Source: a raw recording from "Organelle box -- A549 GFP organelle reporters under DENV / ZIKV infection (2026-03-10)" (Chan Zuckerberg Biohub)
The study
Live A549 human lung adenocarcinoma cells, each well carrying one GFP-tagged organelle marker (NPM1, H2BC21, ACTB, SLC3A2 or G3BP1), were imaged in 3D every 6 hours on a spinning-disk confocal in two uninfected wells, one Dengue-virus well and one Zika-virus well. The collection allows a marker to be compared across these conditions.

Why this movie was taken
It is one field of uninfected control well B5, one of 29 uninfected fields with this marker (wells A5 and B5); Dengue (C5) and Zika (D5) have 16 fields each. Left panel: GFP-tagged G3BP1, a marker for stress granules, as a maximum projection that may not span the cells' whole depth, shown with gamma 0.7; the brightest parts can saturate. Right panel: label-free phase of the same field, one plane, reconstructed from brightfield. Scale 0.353 µm per pixel. Only 4 frames, at 0, 6, 12 and 18 h after the first frame; no virus was added to this well. Cells can move, divide or detach unseen between frames. Bleaching, drift and focus are uncorrected. Fields of one well may overlap and are not independent replicates. The field was not chosen for what it shows.

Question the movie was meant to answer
Without virus, how is G3BP1 distributed in the cells, and do its distribution, cell shape or cell number change over 18 h?

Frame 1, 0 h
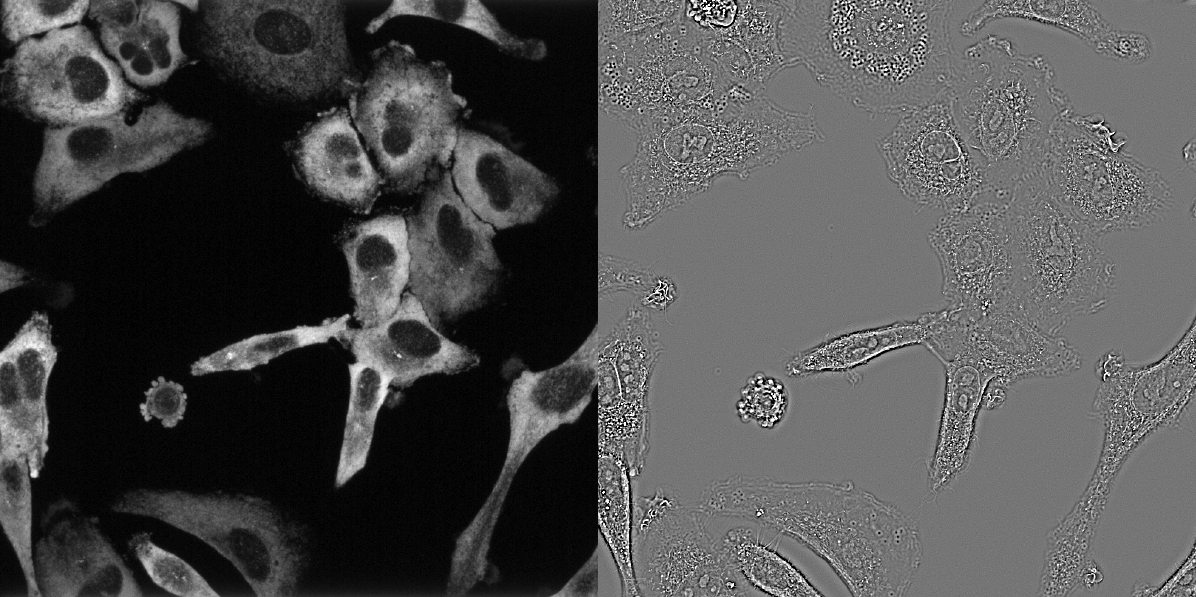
These A549 lung carcinoma cells are growing without virus, and their G3BP1 is dispersed through the cytoplasm, the state expected when translation is running. G3BP1 is an RNA-binding protein. Work in other systems shows that when stress blocks translation initiation, often through eIF2α phosphorylation, ribosomes run off and the exposed mRNA drives G3BP1 to condense into stress granules within tens of minutes. Dengue and Zika viruses can interfere with that response, so this well supplies the baseline, although six-hour sampling could miss a brief episode.

Here G3BP1 fills the cell bodies and extensions finely and evenly and is largely excluded from the nuclei. A few cells carry one or a few small bright spots, often beside the nucleus. Those are too sparse to suggest a general stress response; they could be small granules, other reporter-rich clusters or autofluorescent lysosomes. Cells differ in overall signal, probably through expression level and thickness, since broad, flat cells look dimmer.

The cells form loose islands with open substrate between them, ranging from spread epithelial shapes to narrow spindles. One cell near the upper edge has several nuclear lobes or nuclei, suggesting an earlier faulty division. A lone rounded cell is covered in blebs, consistent with dying, though one frame cannot prove it.

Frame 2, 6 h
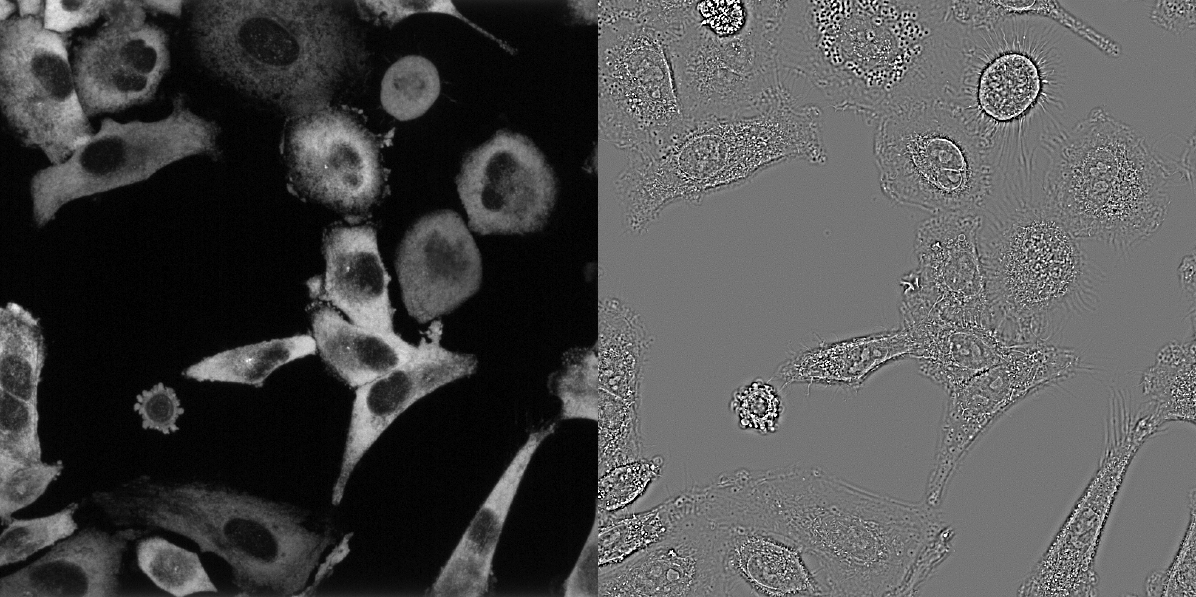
Without virus, these cells keep G3BP1 dispersed while they crawl, change shape and apparently enter division. No cell shows the many cytoplasmic granules of a stress response, even those rounding up. A few cells again have one or two small spots beside the nucleus; if these are the same structures, they outlast typical transient stress granules, but six-hour gaps cannot show continuity.

In the upper island, one broad cell has pulled in to a sphere anchored by radiating retraction fibres, its footprint falling from about 1,400 to 400 µm², and its nuclear shadow is blurred. That fits mitosis, when nuclear-envelope breakdown lets cytoplasmic protein mix inward, though no chromosomes are labelled. Below it, a cell has drawn in its edges, leaving fibres, and its nuclear outline is indistinct; it may be entering mitosis or simply thicker. Its neighbour has separated and become circular in outline but has not shrunk, and it keeps a clear, bilobed or double nucleus, so it is not evidently dividing.

The lone blebbed cell has barely changed, arguing for a dying or dead cell rather than brief blebbing.

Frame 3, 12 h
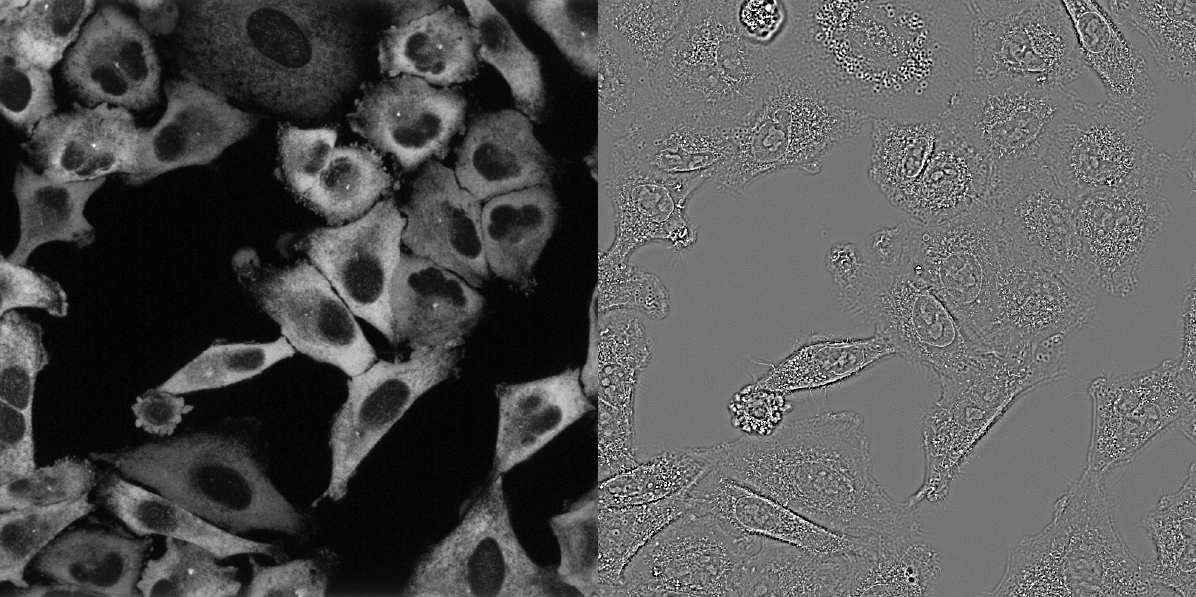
These uninfected cells have been dividing, and their islands have filled in. The mitotic sphere is gone, and two cells with kidney-shaped, G3BP1-poor nuclei lie near its place, probably its daughters. Sharp nuclear exclusion fits envelopes having re-formed and G3BP1 staying in the cytoplasm. The three cells nearest it have also given way to closely apposed pairs, taking this group from about four cells to eight. The same happens in the separate island across the bare ground, where a dim wedge-shaped cell is replaced by two similarly dim cells, and its brighter neighbour probably by two brighter ones. Bright parents giving bright pairs and dim parents dim pairs favours division, since daughters inherit the reporter, though thickness also affects brightness and six-hour gaps leave room for migration. The bilobed cell I judged not evidently dividing at 6 h may therefore have divided afterwards.

G3BP1 remains dispersed, so division and respreading left no sign of a lasting stress response. Several new cells carry one compact spot beside the nucleus, unlike the scattered granules typical of stress. The spindle cell's bright spot is fainter but still present; a change of depth could explain that as well as a loss of material. The blebbed cell remains, now touching that spindle cell.

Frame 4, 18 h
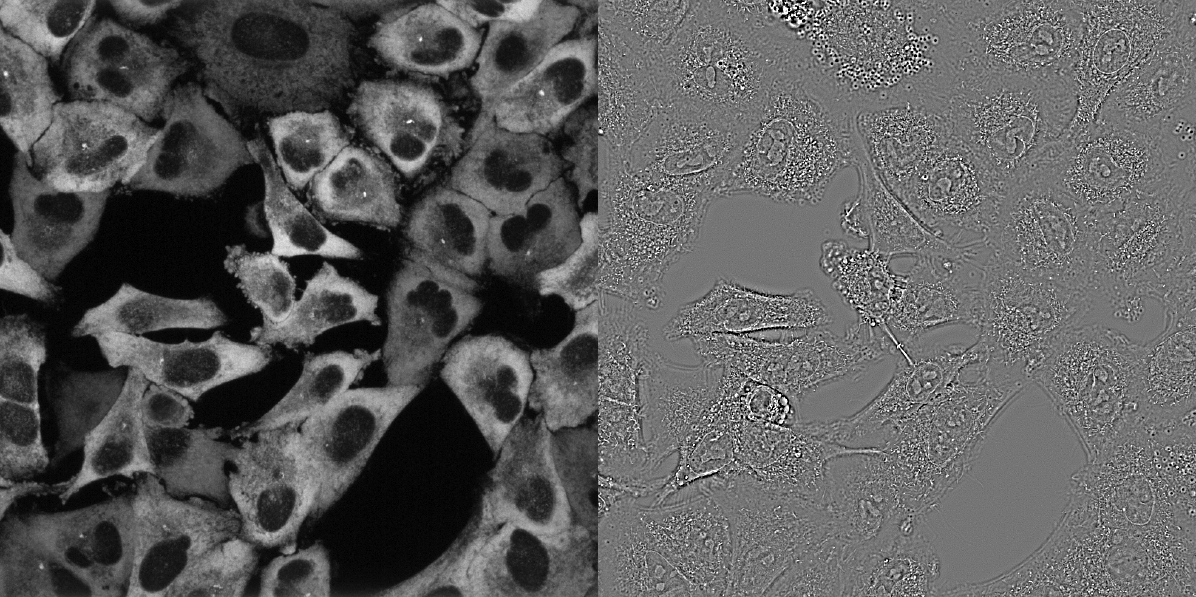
The uninfected cells keep spreading, migrating and multiplying while G3BP1 stays dispersed and largely outside their nuclei. Where two broad cells lay below the island, about four smaller, separated cells now sit, two with ruffled or blebbed margins. One of these blebbed cells is tied to a cell further down by a straight thread about 20 µm long with a refractile bead at its middle, in label-free phase. That is the form of a cytokinetic bridge with its midbody, the microtubule-packed remnant of division, so these two are probably sisters that have crawled apart before the bridge was cut. Blebbing is common as cells respread after mitosis and need not mean damage here.

A broader elongated cell holds the spindle cell's place, and a second lies parallel to it on ground that was bare; they may be its daughters. A cell with a lobed nucleus has crawled into contact with the main island. One neighbour keeps its many-lobed nucleus and has not visibly divided, so this abnormality outlasts a passing mitotic stage. The blebbed cell seen from the start is still there, with the same round body and nucleus, but neighbours now press around it and its blebs show mainly on its free side.

Several cells show a single bright dot or short rod beside the nucleus, but none shows widespread granules. Across these four samples, growth and crowding reshape the population without evident sustained G3BP1 condensation.

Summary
Uninfected A549 cells keep G3BP1 soluble in the cytoplasm while they divide, crawl and close gaps. In other work, mRNA released from polysomes triggers stress granules, with G3BP1 promoting their assembly (PMC10824102). No cell here shows that widespread granular pattern. At 0 h, loose islands of spread and spindle-shaped cells contain dispersed G3BP1 that is largely excluded from nuclei. At 6 h, one cell is a sphere on retraction fibres with a blurred nuclear shadow, fitting mitosis, and a second has drawn in its edges and may be entering it. By 12 h, likely daughter pairs have taken the places of about four cells in that island and probably two in another, with sharp nuclear exclusion again. Each pair resembles its presumed parent in reporter brightness. By 18 h, cells cover about three quarters of the field, up from 40% at 0 and 6 h. Two smaller cells below the island have ruffled or blebbed margins, and one is joined to a likely sister by a beaded thread that fits a cytokinetic bridge and midbody. A probably dying blebbed cell persists in place from 0 to 18 h, finally hemmed in by neighbours. Division probably drives much of the growth, but migration also contributes and the six-hour gaps hide individual histories.

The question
Partly answered. All four frames show G3BP1 finely dispersed through the cytoplasm, with no evident sustained stress-granule response; some cells carry one or a few unexplained spots. Two other uninfected fields look the same, whereas in one Dengue and one Zika field examined for comparison some cells fill with granules by 12 h, so this reporter can show such a pattern. Cell shape changes clearly: rounding and edge withdrawal at 6 h, respreading at 12 h, crowding with mixed shapes at 18 h. By eye count, including cut-off cells, the field goes from about 25 cells to 28, 36 and nearly 50. Division cannot be fully separated from migration. Brief granule episodes could be missed, brightness is not a reliable measure of protein amount here, and one field cannot represent all controls or establish a viral effect.

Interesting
1. Many cells have one bright dot or rod beside the nucleus, sometimes in its indentation, most noticeably at 12 and 18 h but already in some at 0 and 6 h. Other uninfected fields show such dots too. It could be G3BP1 near the centrosome, an aggregate of tagged protein, or an autofluorescent lysosome. Its presence is fairly certain, its identity unknown. Test with untagged cells, γ-tubulin, PABP and lysosome staining, and cycloheximide, which should dissolve true stress granules.

2. Kidney-shaped, multilobed or multiple nuclei recur, including among presumed daughters of a cell whose nucleus was oval at 0 h, and in other uninfected fields. Some lobes persist to 18 h, while a cell with about four lobes at 0 h shows two at 18 h. Chromosome missegregation, failed cytokinesis or incomplete reshaping after mitosis could explain them. I am confident of the shapes, not the cause. Image a DNA and lamina marker every few minutes, with untagged and low-light controls.

3. One very broad, G3BP1-dim cell keeps a large nucleus and a ring of coarse perinuclear vesicles or droplets without visibly dividing. It may be polyploid or senescent; this is a tentative guess, and flatness could explain its dimness. Test DNA content, EdU uptake, β-galactosidase activity and lipid staining.

